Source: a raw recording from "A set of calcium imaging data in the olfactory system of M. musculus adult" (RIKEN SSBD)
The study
In vivo two-photon GCaMP imaging of the adult mouse olfactory system, from sensory neurons to mitral/tufted cells. The collection was made to compare activity during different kinds of nasal airflow (natural breathing, artificial sniffing, continuous flow) and during odors at several dilutions.

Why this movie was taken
It is the continuous-airflow recording with valeraldehyde 1:100000; a periodic-airflow one (one artificial sniff per 0.6 s) is its counterpart. Odor, dilution, airflow and target (olfactory bulb, mitral/tufted dendrites in glomeruli) are inferred from labels or context. The odor itself may be pulsed. Both panels show the same 509 x 24 µm strip. Top: GCaMP fluorescence (gray, brighter when calcium rises). Bottom: dF/F against the mean of 41-46 s: black no change, red +30%, yellow +80%, white +150% or more, blue -25%, cyan -50%. Frames are 0.106 s apart, each the mean of 3 scans, from 41.0 to 60.8 s of a 315 s recording. Stimulus times were not recorded; first odor onset, about 48 s, is inferred from signals in sampled trials of the series. No motion or bleaching correction; the recording may be uneventful.

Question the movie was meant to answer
Does calcium change in this strip around a dilute odor presentation under continuous airflow, and if so when and where?

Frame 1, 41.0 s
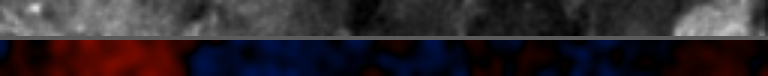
This strip crosses the glomerular layer of a living mouse's olfactory bulb, where mitral and tufted cells spread their apical dendritic tufts. Each glomerulus normally collects axons from sensory neurons expressing one odorant receptor. Their glutamate depolarizes the tufts, calcium enters through NMDA receptors and voltage-gated channels, and GCaMP brightens; periglomerular and short-axon cells restrain that drive. Because sister tufts share input and are coupled to one another, a glomerulus tends to signal as a unit. Sensory neurons also respond to the mechanical push of air (PMC8007577), so sniffing usually paces the bulb; steady flow should weaken that rhythm, and the experiment asks whether dilute valeraldehyde still recruits particular glomeruli.

About seven seconds before the inferred odor onset, the tufts are already unevenly active. A domain roughly 80 µm wide near one end sits about 10-15% above its own 41-46 s average and stops abruptly at its neighbour, which lies slightly below average. That glomerulus-sized border suggests shared spontaneous or airflow-driven activity, though tissue movement in depth could contribute. The compact, brightly labelled glomerulus at the opposite end is only faintly raised, so its high resting fluorescence probably reflects dense labelled dendrites or more indicator. The dark gaps may be vessels or unlabelled tissue.

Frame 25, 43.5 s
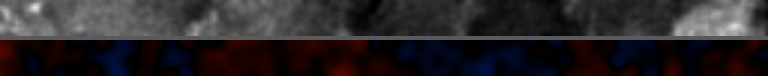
The tufts remain in a fluctuating pre-odor state, and no glomerulus enters a lasting response. The domain that was raised at 41.0 s reaches about 15% at 41.1 s and is just below average by 41.3 s. It rises more weakly, by about 8%, near 41.9, 42.7 and 43.3 s, with dips of 5-7% between. Its earlier elevation was therefore one brief swing, not a sustained level.

The border with its neighbour recurs: at 41.5 s the neighbour is the higher of the two, about 10% above average while the first domain is 7% below. Such opposite swings fit separate glomerular units, each with its own sensory drive and local inhibition, better than a shared brightness change. They don't establish that one inhibits the other. Landmarks hold their places, so sideways slip is small, but slight movement in depth could still contribute.

The brightly labelled glomerulus also dips briefly, by about 5% at 43.1 s, and recovers. The first domain's rises, roughly 0.6-0.85 s apart, hint at residual breathing-linked input, but they are weak and uneven and the other domains do not share them. Any odor response will have to outgrow or outlast swings of up to about 15%.

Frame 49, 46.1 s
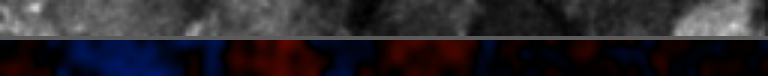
The tufts in one glomerulus-sized domain produce another brief burst, still about two seconds before the inferred odor onset. After weak, widespread dips and rises, the domain that was high at 41.0 s climbs to about 15% above average at 45.7 s, up to 20% in places, matching its first swing. It is slightly below average 0.4 s earlier and again 0.4 s later, and most of the rise is over within 0.1 s. Such a short event fits a synchronized burst among sister tufts, probably triggered by spontaneous or residual airflow-linked input and cut short by local inhibition. Airflow is a good candidate: in the counterpart recording with paced sniffs, this same domain follows each sniff most strongly of all, swinging by about 25-30% either way.

Other domains do not follow it. At 45.7 s one farther along dips by about 7% while another, beside the brightly labelled glomerulus, rises by as much; at 46.1 s the dipped domain is mildly raised and the burst domain is below average again. This mixture argues against a common brightness change, though depth movement could still add to it. Odor-evoked input should stand out from such swings by its size, its duration or the number of glomeruli joining in.

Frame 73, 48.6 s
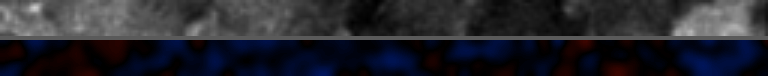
The tufts stay in their fluctuating baseline state, with no odor-like recruitment by 48.6 s, about 0.6 s past the inferred onset. Each swing is small and soon reverses. The domain that burst at 45.7 s is below average at 46.1 s, about 5% raised at 46.8-46.9 s, low again at 47.4-47.8 s, and rises about 10% at 48.1 s before returning to average. A domain farther along stays about 5% raised at 46.1-46.5 s and is below average by 46.9 s, consistent with brief input to its own sister tufts.

At 47.8 s most domains dip slightly together, by 3-6%, while the brightly labelled glomerulus stays near average. A shared drop in airflow-linked drive could do this, but so could slight depth movement, and it is gone by 48.2 s.

The lack of a response does not yet show that the odor is ineffective: delivery, olfactory transduction and GCaMP's rise add delay, weak odor can recruit slowly, and the onset time is itself uncertain.

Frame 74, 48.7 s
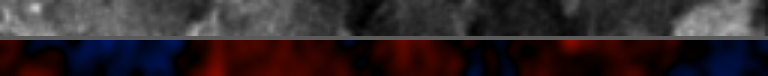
Tufts in several neighbouring glomerular domains brighten together, but this is not yet a clear odor response. Within 0.1 s, the burst domain's neighbour and most domains beyond it go from about average or slightly below to only 4-7% above. The burst domain goes the other way, dipping about 4%, while the brightly labelled glomerulus stays slightly below average. The split falls at the same border seen earlier, again supporting separate glomerular units.

So shared and sudden a rise probably reflects input reaching many glomeruli at once, such as an airflow-linked sensory volley or the leading edge of an odor-driven one. Slight depth movement could also brighten some domains and dim others. The rise is no larger than the earlier swings and rests on one frame, so whether it persists and grows in particular glomeruli will be the test.

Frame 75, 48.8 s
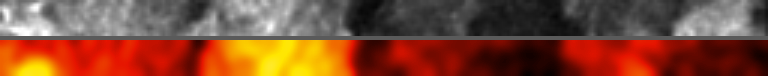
Mitral and tufted tufts are now strongly recruited in particular glomeruli, the first change that clearly outgrows the background swings. In about 0.1 s, the burst domain's neighbour climbs from 7% to roughly 65% above average, up to 80% in places. The burst domain reverses its dip and reaches about 30%, while a compact patch at its outer end averages about 50% and approaches 80% at its core. Another domain, beside the brightly labelled glomerulus, rises about 25%, but that glomerulus and the tissue between change less, by about 5-20%.

This uneven recruitment, about 0.8 s after the inferred onset, fits valeraldehyde driving sensory axons with suitable receptors, their glutamate depolarizing sister tufts together. The abruptness suggests a synchronous volley rather than the slow recruitment I allowed for. Raw fluorescence rises within stable borders, making depth movement an unlikely main cause. The neighbour's weak rise at 48.7 s may have been the start of this response. An unusually large airflow-driven burst remains possible until persistence is seen.

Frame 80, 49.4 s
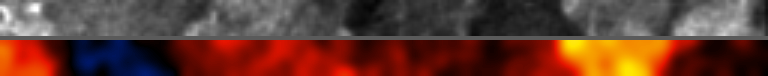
The tufts complete a strong, brief volley whose timing differs between glomeruli. The burst domain peaks first, near 43% at about 48.95 s, and is back to average by 49.3 s. Its neighbour and the compact outer patch peak about 0.1 s later, above 100% at 49.0-49.1 s; the neighbour then falls to about 20% by 49.4 s. The domain beside the brightly labelled glomerulus reaches nearly the same height at 49.1-49.2 s and still holds roughly 60%. Different sensory drive and local inhibition could produce these separate time courses.

The outer patch stays raised while the burst domain beside it empties, so that patch probably belongs to another glomerulus. The burst domain's dip at 49.4 s is slight, within its earlier fluctuations, so lost excitation is enough to explain it.

The brightly labelled glomerulus and middle tissue did join: each reaches about 45-50% at 49.1 s, and even the dimmest tissue between rises by about a quarter. Recruitment is therefore graded across the strip rather than confined to a few glomeruli. Odor remains the likeliest cause, but such rapid decay under steady flow also suits a breath-like volley; recurrence will help decide.

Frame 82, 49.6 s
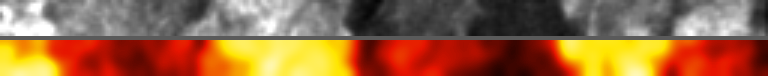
Mitral and tufted tufts are hit by a second volley before the first has fully cleared, and the same glomeruli lead it. The burst domain's neighbour reverses its decay, climbing from about 20% at 49.4 s to 45% at 49.5 s and nearly 90% at 49.6 s, with a sharp far border. The compact outer patch climbs from about 35% to 85%. The domain beside the brightly labelled glomerulus had not emptied and goes from about 60% to just above 80%, so new calcium entry probably adds to what remained.

The burst domain leaves its slight dip within 0.1 s and reaches about 20-25%. The brightly labelled glomerulus and part of the middle tissue rise again too, to about 25-30%.

The two upstrokes are about 0.6 s apart. That matches the artificial-sniff period of the counterpart recording, where the same strip also answers with two volleys about 0.6 s apart. The shared timing favours an odor pulsed by the delivery system over chance breathing, although residual breathing at a similar rate is not excluded. An isolated spontaneous burst now looks unlikely.

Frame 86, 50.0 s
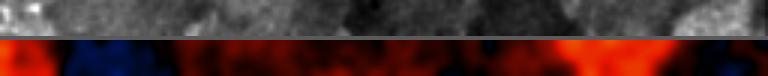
The second volley ends and the tufts empty of calcium quickly, so the odor is not holding these glomeruli at a steady level even though airflow is continuous. The burst domain's neighbour peaks at nearly 100% at 49.7 s, about 0.64 s after its first peak, then drops to about 30% by 49.9 s and 7% by 50.0 s. Sensory drive must have fallen sharply, probably helped by presynaptic and local inhibition, while pumps and exchangers cleared the calcium.

The domain beside the brightly labelled glomerulus and the compact outer patch again keep more, about 30% and 25%. This repeated lag suggests longer input or slower calcium clearance there; in the paced-sniff counterpart only the first of these two decays clearly late, so its slowness is the more dependable.

The burst domain empties first, reaching average by 49.9 s and lying only about 3% below it at 50.0 s. That is within its ordinary swings, so no special suppression after the volley is needed. The brightly labelled glomerulus also returns to average.

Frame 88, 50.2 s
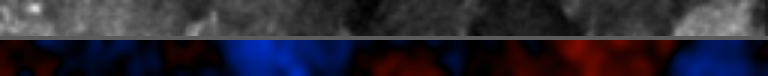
The mitral and tufted tufts finish clearing the second volley, and one strongly driven glomerulus now falls below its pre-odor level. The burst domain's neighbour drops from about 7% above average at 50.0 s to 4% below at 50.1 s and about 10% below at 50.2 s. Calcium removal alone should return it only to its resting level, so the tufts have probably lost ongoing input, through periglomerular or short-axon inhibition or a lull in sensory drive.

The brightly labelled glomerulus also sinks to about 9% below average, despite its smaller percentage response. The domain beside it, driven about as hard as the burst domain's neighbour, is still about 7% raised, so suppression does not simply scale with excitation. The burst domain is near average, and the outer patch has drained almost to average.

No third volley has begun. The earlier spacing of about 0.6 s would have put its onset at about 50.1 s.

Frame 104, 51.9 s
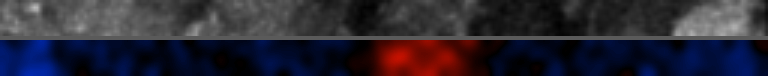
The tufts do not mount a third volley. Instead, three glomerular domains sink below their pre-odor level while the others return to separate, small swings. The burst domain's neighbour falls to about 18% below average at 50.6 s, is near average at 51.1 s, then dips again by about 10% at 51.3-51.5 s. The brightly labelled glomerulus reaches about 13% below at 50.9-51.1 s, and the outer patch stays 5-11% below. Calcium that low so long after the drive ended suggests withdrawn tonic input, through periglomerular and short-axon inhibition or fatigue of the sensory axons. The same three domains sink after the two volleys in the paced-sniff counterpart, so this is probably a true after-effect rather than a chance lull. The strongly driven domain beside the brightly labelled glomerulus does not share it, which points to circuit or receptor differences between glomeruli.

Elsewhere, single glomeruli take turns: the domain beside the brightly labelled glomerulus at 50.7-50.9 and again at 51.6 s, the burst domain at 51.4 s, and a middle domain at 51.9 s, reaching about 15% within clear borders. These resemble the pre-odor bursts, so probably reflect spontaneous input, though weak odor could contribute.

Two volleys and then silence favour a brief, pulsed odor delivery or rapid adaptation over steady pacing by breathing.

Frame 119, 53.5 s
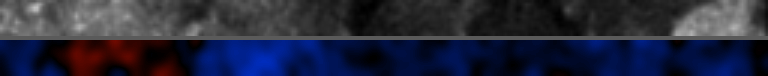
The tufts are back in their pre-odor pattern of brief, separate bursts, while three of the glomeruli that took part in the volleys remain quiet. The middle domain's burst has collapsed by 52.2 s, when the domain beside the brightly labelled glomerulus rises by about 6%. The middle domain returns weakly, by 5%, at 52.6 s. The burst domain then goes from 8-10% below average at 53.0-53.1 s to about 18% above at 53.4 s, and is still patchily raised at 53.5 s. Its size and extent resemble the 45.7 s event, so spontaneous or residual airflow-linked input is enough to explain it.

The burst domain's neighbour never joins in: it is near average at 52.3 s, stays slightly low, then sinks to about 11% below at 53.5 s. That dip follows the burst next door by about 0.1 s, which could suggest lateral inhibition, but both domains are low together at 53.0 s and their swings are otherwise unrelated, so one coincidence proves little. The brightly labelled glomerulus and the outer patch also stay mostly 5-10% below average, while the burst and middle domains do not. Reduced tonic input or sensory adaptation in particular glomeruli therefore explains the low level better than bleaching. Any odor still present is not visibly driving these glomeruli.

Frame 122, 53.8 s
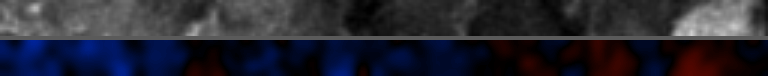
The tufts end one glomerulus's burst, and activity flickers weakly at the other end of the strip. The burst domain's event ends within 0.1 s, leaving it about 5% below average at 53.6 s and 7% below by 53.8 s. That is another short burst whose drive stops abruptly, as before the odor.

Its neighbour, a strong odor responder, stays about 11% below average at 53.6 s, then returns close to average by 53.7-53.8 s. This recovery just after the burst next door fits release from lateral inhibition that outlasts the burst, but a small return of tonic sensory input would look the same. Either way, its tufts are not locked in a lasting adapted state.

The domain beside the brightly labelled glomerulus rises barely, and only in part, at 53.7-53.8 s. The glomerulus itself goes from about 4-6% below average to about 4% above at 53.8 s, up to 8% in places. Brief spontaneous or airflow-linked input is possible, but a change this small on one frame could also be slight depth movement. The strong odor responders do not join, so this is not a third volley.

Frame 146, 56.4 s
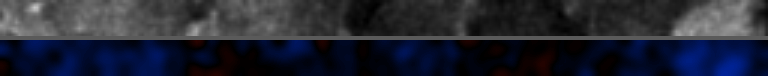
The tufts stay in their background pattern, with no new odor-like volley. The burst domain produces its largest spontaneous event so far, about 25% above average at 54.8 s, rising and falling within about 0.3 s. It is active again, more weakly, at 55.5-55.6 s (11-13%) and 56.2 s (8%). Between these last two it falls to about 12% below average at 55.9-56.0 s. That dip is deeper than any this domain showed after the odor volleys, so a trough below average need not reflect odor-evoked suppression. Losing tonic input or local inhibition after a small spontaneous burst could suffice.

Its neighbour, a strong odor responder, is about 7% below average during the large burst, near average during the second and about 5% low when the burst domain is itself in its trough. Across this stretch the two domains' swings are almost uncorrelated, which favours largely independent inputs over steady lateral inhibition. Other work likewise finds strong lateral inhibition sparse, from only a few surrounding glomeruli (PMC6367436). The middle domain rises slightly with the first burst and dips at the second.

The brightly labelled glomerulus has lost its rise by 54.2 s and is about 9% below average at 56.4 s, so its 53.8 s activity was brief.

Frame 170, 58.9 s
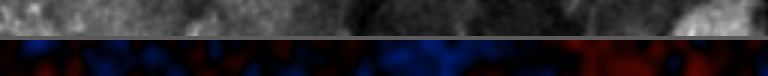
The tufts remain in background activity, with single glomeruli taking short turns and no return of the odor-like volley. The middle domain rises to about 7-8% above average at 57.1-57.4 s and about 5% at 58.5 s, and is at or below average between and at 58.9 s. These are probably brief, spontaneous or airflow-linked inputs to its own sister tufts.

The burst domain's neighbour, next to it across the dark gap, shows no consistent opposition. It is about 8% below average as the first rise begins, but slightly above average by 57.4 s while the middle domain is at its highest, and it stays about 7% low from 58.2 to 58.6 s whether the middle domain is up or down. Largely independent inputs explain this better than inhibition between them. The burst domain is quiet throughout.

The brightly labelled glomerulus is about 6-8% below average for most of 57.5-58.2 s, then about 5% above at 58.3-58.4 s; the domain beside it dips about 6% at 58.0 s and is about 5% raised at 58.9 s. Their recovery shows that the low calcium was reversible, not simply bleaching.

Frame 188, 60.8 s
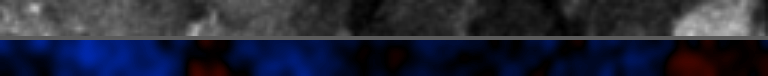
The tufts end this excerpt still in background activity, about 11 s after the odor-like volleys, with no further volley. At 59.5 s the burst domain jumps from about 10% below average to 8% above, while its neighbour is about 9% below. Both are near average by 59.8 s. By 60.8 s the burst domain is itself about 11% below average and its neighbour about 5% low, so separate or reduced inputs explain them at least as well as inhibition between them.

The middle domain rises to about 10% at 60.0 s. The domain beside the brightly labelled glomerulus rises about 6% at 59.5 and 60.5 s, and that glomerulus is patchily raised by a few percent at 60.8 s, probably from separate spontaneous or airflow-linked input. The neighbour, the outer patch and the brightly labelled glomerulus still sit about 3-4% below their pre-odor averages overall; slow recovery or slight bleaching could leave that.

Calcium therefore changed unevenly but across the whole strip around the inferred odor onset, in two brief volleys between about 48.7 and 50.2 s. The paced-sniff counterpart shows a similar pair of volleys at nearly the same time, which strengthens odor as the cause, though without stimulus times or clean-air trials it is not proven.

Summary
In a glomerulus, sensory axons release glutamate onto mitral and tufted tufts. Calcium enters and GCaMP brightens, while periglomerular and short-axon cells restrain the drive. From 41.0 to 48.6 s, glomerulus-sized domains in this strip fluctuated separately, by up to about 15%. At 48.7 s several domains rose by only 4-7%. At 48.8 s the burst domain's neighbour jumped to about 65%, then passed 100% at 49.0-49.1 s. The domain beside the brightly labelled glomerulus and a compact outer patch reached similar heights; the burst domain peaked first and lower (43%), and the middle and brightly labelled glomeruli reached 45-50%. A second volley began at about 49.5 s and peaked at 49.7 s in the same domains, 0.6 s after the first. By 50.0 s calcium was falling fast, slowest in the domain beside the brightly labelled glomerulus. The burst domain's neighbour sank about 18% below average by 50.6 s, and the outer patch and brightly labelled glomerulus also went low. From then to 60.8 s small separate bursts resumed, the largest about 25% in the burst domain at 54.8 s, with no further volley.

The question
Yes for when and where: calcium changed near the inferred 48 s onset, weakly at 48.7 s and strongly from 48.8 s, in two volleys over by about 50.2 s. It was strongest in the burst domain's neighbour, the domain beside the brightly labelled glomerulus and the outer patch, but every domain rose by at least a quarter at its peak. Percentages compare poorly between dim and bright domains because the detector offset is not removed. The 48.8-49.2 and 49.6-49.7 s frames show this best, and 50.0 s shows the uneven decay. Valeraldehyde is the likeliest cause: in the paced-sniff counterpart the same strip gives two volleys of similar timing, with the same three domains driven above about 80%. That recording also shows what steady flow removes. With paced sniffs every domain pulses at the sniff rate, most strongly the burst domain; here that domain's swings are about three times smaller and mostly irregular. One trial each, without stimulus times or clean air, cannot settle the cause or fix the difference in odor response between flows.

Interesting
1. The two volleys, about 0.6 s apart, match the artificial-sniff period and the counterpart's spacing, despite supposedly steady flow. The odor was probably delivered in pulses; residual breathing or incomplete flow steadying are alternatives. The spacing is clear, its cause uncertain. Record respiration and nasal odor concentration together over repeated trials, including clean air.
2. Calcium lingered in the domain beside the brightly labelled glomerulus after both volleys, here and in the counterpart. The outer patch's lag is smaller and not repeated there. Sensory input may last longer, inhibition may be weaker, or calcium clearance slower. I am fairly sure of the first difference, unsure of the mechanism. Image glutamate release and sensory-axon calcium in the same glomeruli.
3. The burst domain's neighbour, the outer patch and the brightly labelled glomerulus fell below their pre-odor level for two to three seconds after the volleys, while the equally driven slow domain did not. The same three fell in the counterpart, so the after-effect is probably real; inhibition, adaptation and loss of tonic input remain open. Compare blank trials, correct for motion and bleaching, and block GABA receptors locally.
4. The burst domain follows sniffs most strongly in the counterpart, yet under paced sniffs its odor-time peaks (about 10-15%) are smaller than its ordinary sniff peaks. Under steady flow it is excited instead (43%). Odor may recruit inhibition that competes with airflow drive in this glomerulus. This rests on one trial each; repeat with several odors and clean air.

